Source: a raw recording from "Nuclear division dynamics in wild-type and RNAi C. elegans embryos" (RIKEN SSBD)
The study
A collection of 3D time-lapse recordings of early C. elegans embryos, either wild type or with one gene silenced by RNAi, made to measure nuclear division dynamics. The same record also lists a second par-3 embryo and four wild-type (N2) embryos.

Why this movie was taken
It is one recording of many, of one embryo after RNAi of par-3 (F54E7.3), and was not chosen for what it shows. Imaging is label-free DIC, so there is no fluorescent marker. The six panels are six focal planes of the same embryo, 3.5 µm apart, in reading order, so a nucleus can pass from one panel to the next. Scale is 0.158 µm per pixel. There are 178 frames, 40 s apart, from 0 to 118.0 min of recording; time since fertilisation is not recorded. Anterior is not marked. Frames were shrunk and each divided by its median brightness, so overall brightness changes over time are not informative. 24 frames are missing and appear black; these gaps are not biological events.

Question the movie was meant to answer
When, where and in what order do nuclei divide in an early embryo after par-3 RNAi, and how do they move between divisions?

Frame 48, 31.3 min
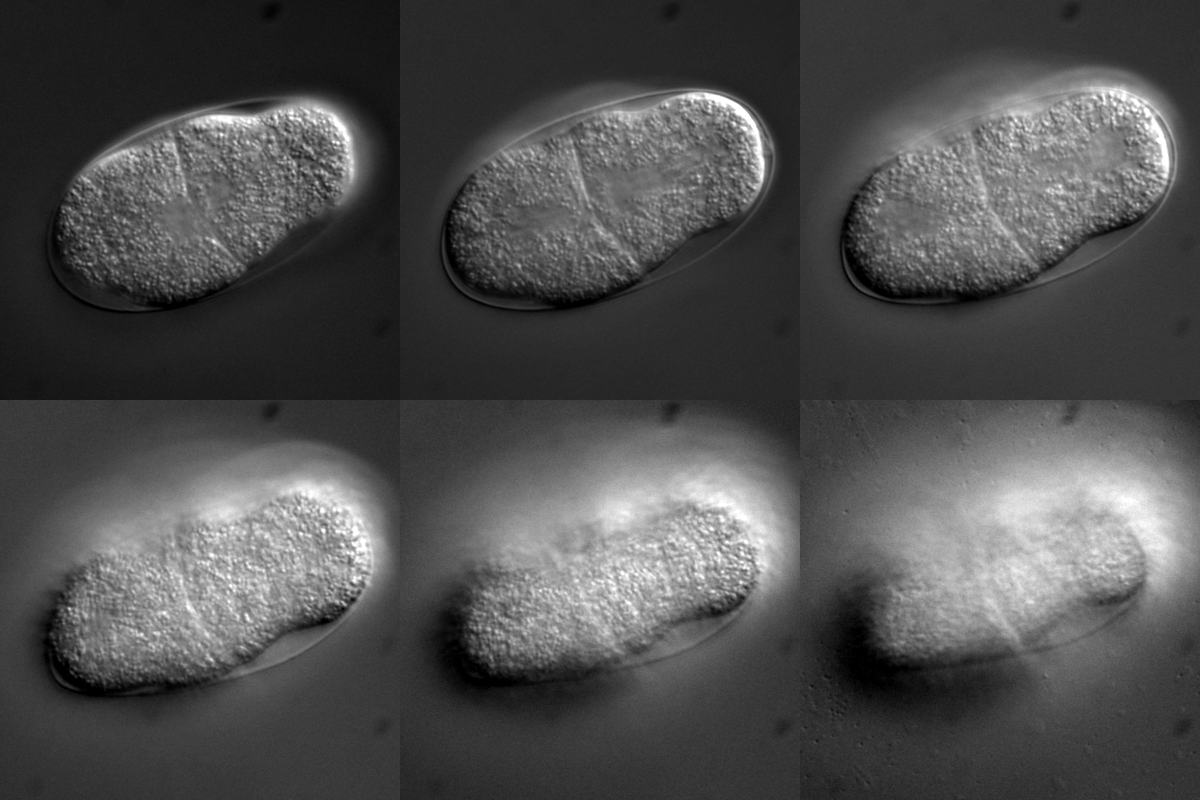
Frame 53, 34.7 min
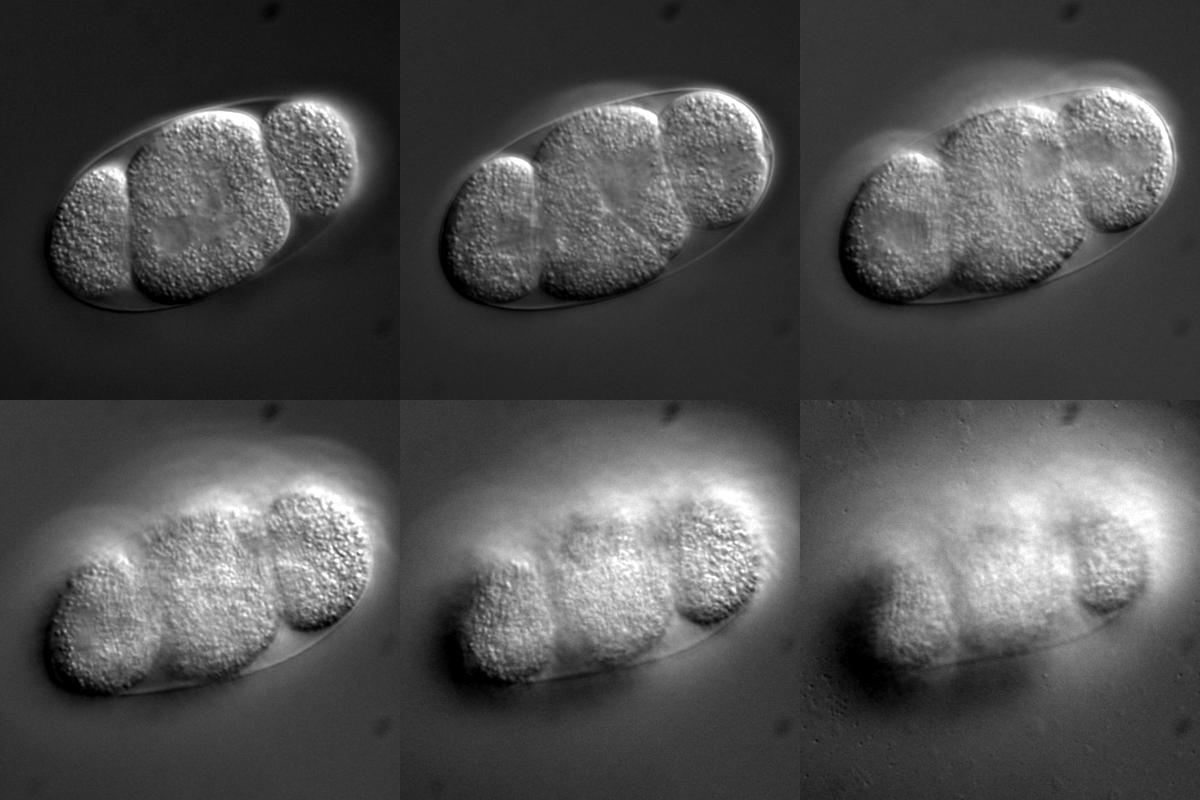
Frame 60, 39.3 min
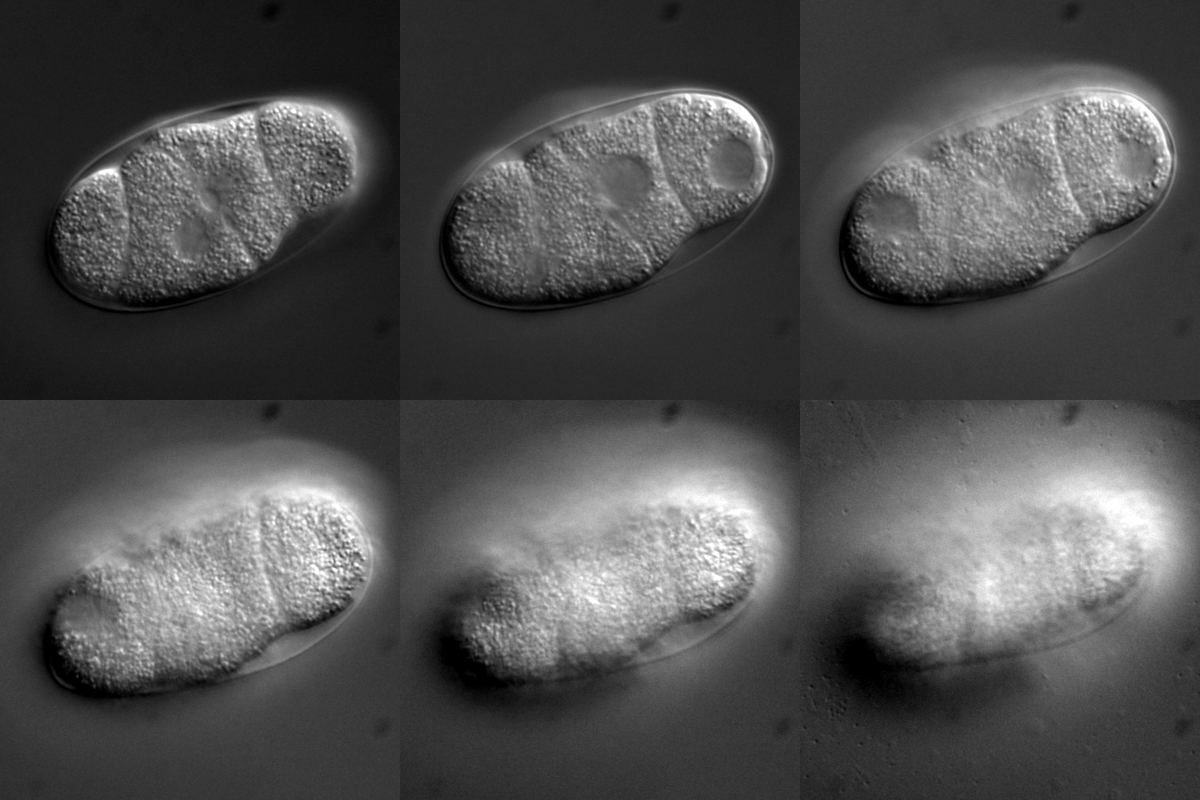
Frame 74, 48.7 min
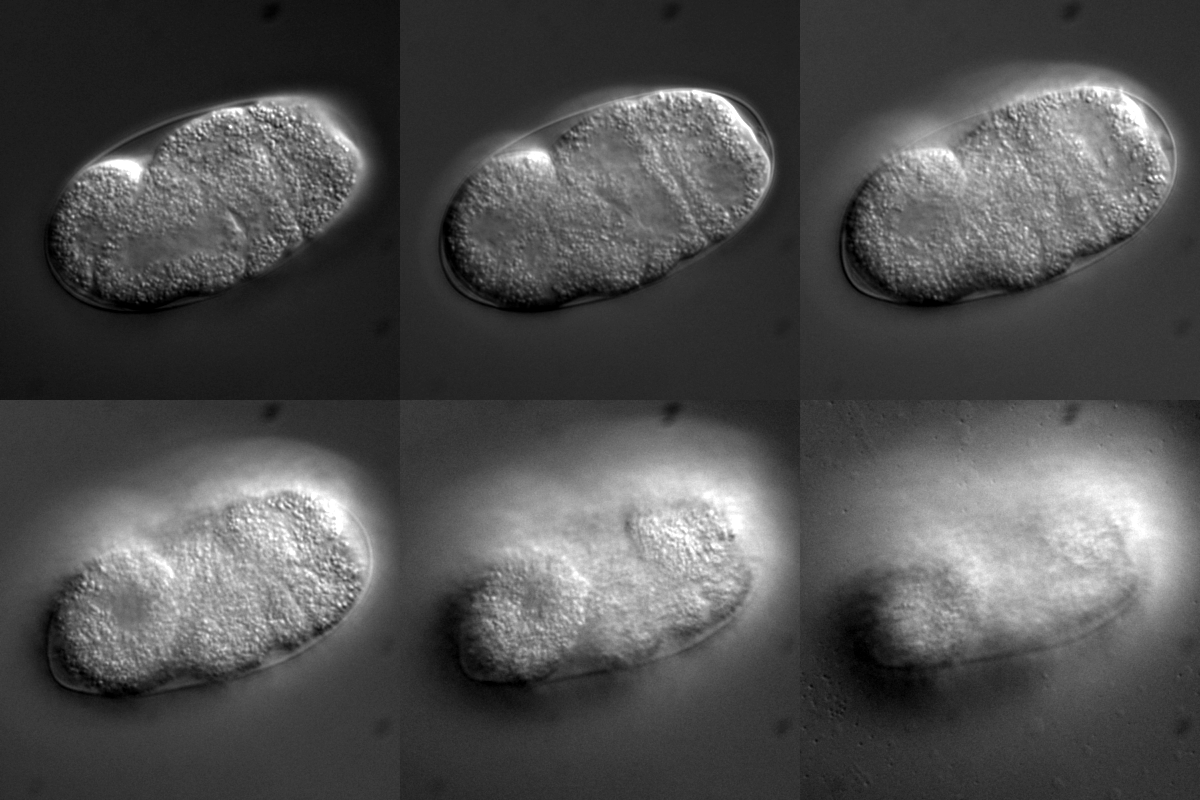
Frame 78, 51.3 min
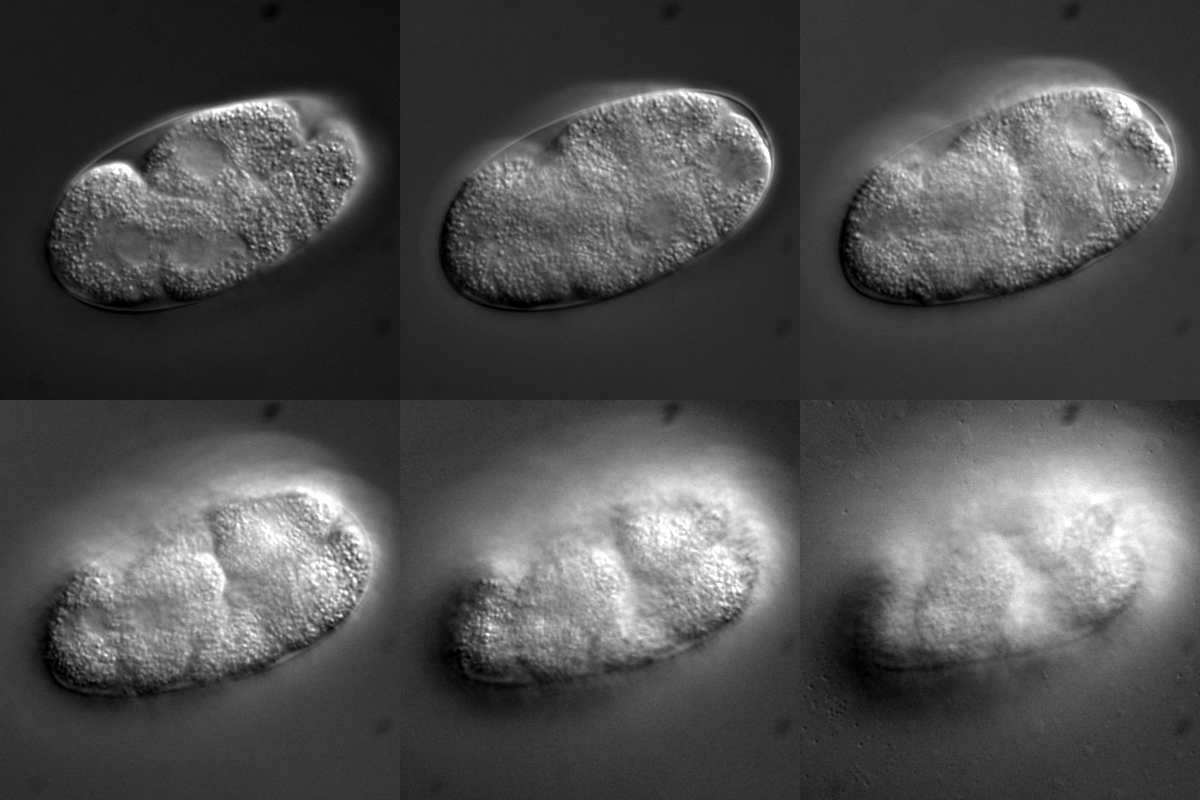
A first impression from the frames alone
Mirror-like spindles in the second round are followed by different anterior and posterior spindles in the third. Both cells divide lengthwise in the second round (31-35 min), the symmetric pattern expected after par-3 loss. In the third round (48-53 min) the anterior end cell is cut from its outer pole by a roughly transverse spindle, while the posterior cells divide approximately along the axis. If the two halves had become equivalent, the two end cells should behave as mirror images. Together with the posterior lag, this suggests that an anterior-posterior difference was hidden, not erased. Alternatively, the different shapes of the end cells and the room left in the shell set the spindles mechanically.

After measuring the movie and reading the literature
End cells divide differently without PAR-3
In one worm embryo depleted of the polarity protein PAR-3, the front end cell divided crosswise and the two rear cells divided lengthwise, but in the only other such embryo the rear inner cell divided crosswise and the two end cells finished at similar slants, so hidden front-back polarity is not established.

What the reader saw is there, in one embryo. What it means fails its first repeat in part, and the cause cannot be tested without polarity markers.

Pronuclear movements place posterior at the left and anterior at the right (inferred). After the first cleavage both cells divide lengthwise, the anterior about 40 s ahead. In the next round the anterior end spindle lies at 74 degrees to the long axis and the cell is cut from its outer pole. The posterior middle spindle lies at 8 and the posterior end at 18. A texture measure agrees firmly for the posterior middle cell (3-4). For the end cells it helps less: its windows favoured the result, and with all planes the posterior end cell read 75-85 because a neighbouring spindle intruded. The furrows carry the end-cell contrast. No projection or averaging was involved.

In the other par-3 embryo the polar body lies at the left, taken as anterior. Early in anaphase its anterior end spindle is at about 60 degrees and its posterior end at about 23-34. So the end-cell difference has the same sign in 2 of 2 embryos. But the posterior spindle then turns to about 50-60, the cell is also cut at its outer pole, and the end cells finish alike. The posterior middle cell divides at 81-83, not along the axis, and the anterior middle cell appears the last to enter division. So "both posterior cells along the axis" holds in 1 of 2 embryos, as does the posterior lag.

The main embryo is not simply recovering wild-type behaviour. In the one wild type measured, the AB daughters were tilted (58, 63), EMS axial (16) and P2 steep (71) with an outer-pole furrow. The main posterior end cell does the opposite of P2.

Cell shape alone does not explain it either. Both end cells look taller than long about four minutes before division, yet only the anterior one divides crosswise. These are hand outlines of two cells; depth tilt and later rounding stay open.

I favour orientation set by local packing and contacts and altered during cytokinesis (about 60%), with residual polarity a serious rival (about 30%). Both are inferences. The nearest paper opened, PMC7394549, shows spindle turning in par-6 and par-2 depleted embryos; PMC7972452 shows variable orientation after equalised cleavage. What remains is a set of third-round angles in two par-3 embryos. The original par-3 papers could not be read. Many embryos with labelled centrosomes and PAR proteins would decide it.

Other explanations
1. Residual anterior-posterior polarity (partial RNAi or PAR-3-independent), about 30%. For: anterior pair steep and posterior pair axial in the main embryo; same end-cell sign at early anaphase in 2 of 2; slight anterior lead. Against: posterior middle cell transverse and end cells converging in the second; anterior middle cell, not a posterior one, last there. The main posterior end cell (18) is unlike P2 in the one wild type measured (71, outer-pole furrow), so this is not simply the wild-type pattern re-emerging.

2. Long-axis rule as sole cause, about 10%. For: the anterior end cell is transversely elongated (aspect 1.30-1.36, axis 84-90) and divides that way. Against: the posterior end cell is also transversely elongated in 4 of 4 planes traced at frame 69 (aspect 1.36-2.22, axis 67-82) yet divides lengthwise. One hand outline per plane, about 4 min before anaphase; depth tilt and later rounding into the shell gap are not excluded. Outlines were made for 2 cells of 1 embryo; the second embryo was not outlined.

3. Projection, sampling or reading artefact, under 5% for the main contrast: nothing was averaged or projected, planes were read singly, and the furrows agree. Coarse 3.5 um depth steps, dark frames and weak elongation (1.7, versus 1.1-1.3 in interphase) make the second embryo's early posterior-end value uncertain.

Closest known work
Nearest opened: PMC7394549. par-6 RNAi posteriorises and par-2/chin-1/lgl-1 RNAi anteriorises; both cells of the two-cell embryo then behave alike in flow and spindle skew, and compression changes skew. Same: fate-equalised embryos, spindles turning in cytokinesis. Differs: not par-3, and the par-6 test is of the AB and P1 divisions. Left as new: only third-round angles in two par-3 RNAi embryos.

PMC7972452 (passages opened): equalised first division gives variable division orientation, including EMS skew; lin-5, not par-3.

PMC4501849 (passages opened): RNAi screen of division asynchrony between sisters; passages returned did not include par-3; timing, not angles.

PMC5062000 (passages opened): review of PAR proteins and cleavage orientation; no third-round par-3 angles in passages read.

PMC5769634 (abstract only): eggshell shape alters cell arrangement; not spindle angles after par-3 loss.

PMC11030239 (abstract only): EMS spindle turned onto the axis by P2 contact, a possible contact mechanism.

Original par-3 mutant papers were not found in the open set and were not read.

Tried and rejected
All-plane texture axis of the main posterior end cell (75-85) was set aside because of the neighbour's spindle; planes 3-4 were used instead, chosen after the fact and with little depth information. Texture boxes differed in shape between end cells and favoured the result. The long-axis rule was tried on two cells only. Repeat viewing of the second embryo's frames 72-79 was blocked by the picture limit; those frames rest on earlier sheets and texture. Two opened wild types were viewed, not measured; the fourth was not opened.

